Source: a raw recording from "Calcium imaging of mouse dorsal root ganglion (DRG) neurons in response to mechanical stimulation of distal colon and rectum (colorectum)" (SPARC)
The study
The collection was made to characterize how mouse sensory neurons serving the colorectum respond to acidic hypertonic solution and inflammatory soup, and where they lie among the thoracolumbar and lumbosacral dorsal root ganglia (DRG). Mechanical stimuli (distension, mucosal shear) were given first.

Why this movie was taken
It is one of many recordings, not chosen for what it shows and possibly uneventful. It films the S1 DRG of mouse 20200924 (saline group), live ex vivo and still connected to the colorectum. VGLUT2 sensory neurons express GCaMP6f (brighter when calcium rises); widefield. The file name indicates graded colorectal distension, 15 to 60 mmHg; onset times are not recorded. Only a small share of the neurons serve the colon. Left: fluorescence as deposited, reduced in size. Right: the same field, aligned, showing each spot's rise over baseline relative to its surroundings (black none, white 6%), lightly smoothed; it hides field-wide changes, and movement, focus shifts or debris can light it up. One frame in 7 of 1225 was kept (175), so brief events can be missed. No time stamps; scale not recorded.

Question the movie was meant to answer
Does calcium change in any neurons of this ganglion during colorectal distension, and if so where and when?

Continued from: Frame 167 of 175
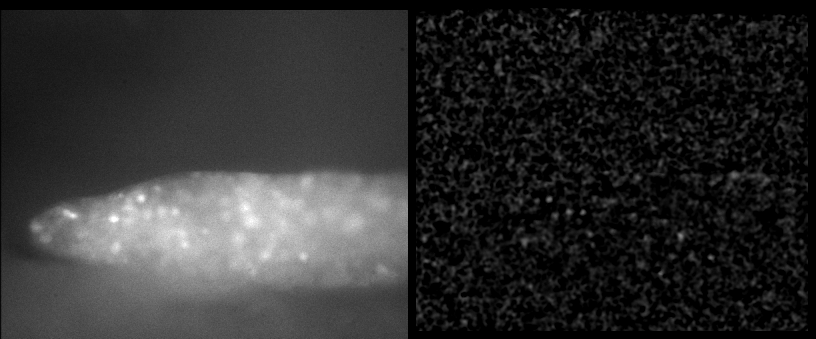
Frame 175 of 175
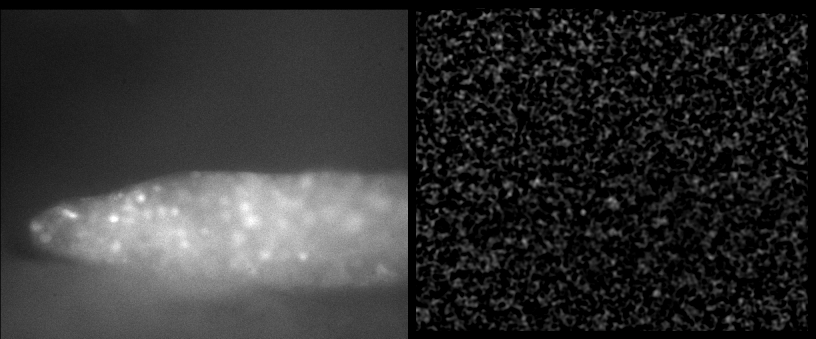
The neuron in the middle of the ganglion, toward its lower side, clears its calcium, and the ganglion ends the recording quiet. Its spot is briefly a little stronger, then fades over about six frames to near background, while the small somata at the base of the tapered part and the upper-margin patch roughly hold their level and the tissue does not move. A separate, gradual loss of this kind fits pumps and exchangers restoring resting calcium after a bout of low-rate firing. The steady base somata still look displaced rather than active; their lower visibility in the final frame comes with grain rising everywhere, including outside the tissue, so it does not show calcium loss.

Across the movie, the broad soma and the small neuron by the lower margin are the best candidates for distension responses, because their calcium rose with the inferred pressure steps. The mid-ganglion neuron is a weaker candidate. The neuron in the tapered part and the one near its base clearly changed too, but not in time with the steps.

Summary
Sensory neurons of the S1 ganglion carry signals from pelvic targets toward the spinal cord. Stretch of the colorectal wall can open mechanically gated channels in their endings; if the resulting spikes invade a soma, calcium enters and GCaMP6f brightens, then dims as calcium is cleared.

The ganglion moved in four evenly timed pulls, each larger than the last (about frames 8 to 31, 40 to 64, 73 to 96 and 105 to 129), with rests of seven or eight frames. Two other distension recordings of this ganglion move at the same frames, and an L5 ganglion of another mouse at nearly the same ones. Four 5 s steps of 15, 30, 45 and 60 mmHg were used in this kind of preparation [PMC6513768], so the pulls very probably mark the pressure steps.

Most somata showed no calcium change of their own; they lit up with the margin between steps, or turned dark-centred in the third and fourth, through movement and defocus. A broad soma far from the tapered end rose within a few frames of steps 1, 2 and 3 and decayed after each. A small neuron near the lower margin fired faintly at step 2, in bursts through step 3 and most strongly at the start of step 4. Three others were not clearly step-locked: one in the tapered part was raised from frame 1 and faded by about frame 60; a different one near the base of that part rose at the last release and cleared by 145; and one mid-ganglion rose near 156 and faded by the end.

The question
Yes, calcium changes in a few neurons, and in two the timing fits distension, although pressure is inferred from movement. The broad soma decayed over about six frames after the first release and recovered late in step 2, both with the tissue still, which focus does not explain. The lower-margin neuron rose and fell repeatedly while steps 3 and 4 were held. At matching positions in a second recording of this ganglion, both were active during the steps, as was the mid-ganglion neuron. The broad soma's silence in step 4 is uninformative, because defocus was then worst. The neuron near the base of the tapered part changed calcium convincingly but after the release. Responses hidden by movement, or too brief for the sampling, cannot be excluded.

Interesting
1. The movement is a usable pressure clock. Its step-like timing is near certain; that pressure drives it is highly probable, and that each pull is a particular pressure is moderately so. Synchronised pressure and gut video, or repeating the protocol with the nerve cut, would test this.

2. The two step-locked neurons may differ in threshold and adaptation. The broad soma responded from the first step, often with a plateau; the lower-margin neuron grew with pressure and fired in bursts. Confidence is low to moderate, because in the second recording the lower-margin neuron was active in all four steps. All 1225 frames with depth-tracked imaging and repeated steps would settle it.

3. Two neurons were active after the last release, which could be after-discharge, a response to emptying or spontaneous firing. Confidence is good that calcium rose and low that distension caused it; at the matching positions in the second recording neither rose again after the last release. Recordings without distension and retrograde tracing from the colorectum would separate these.

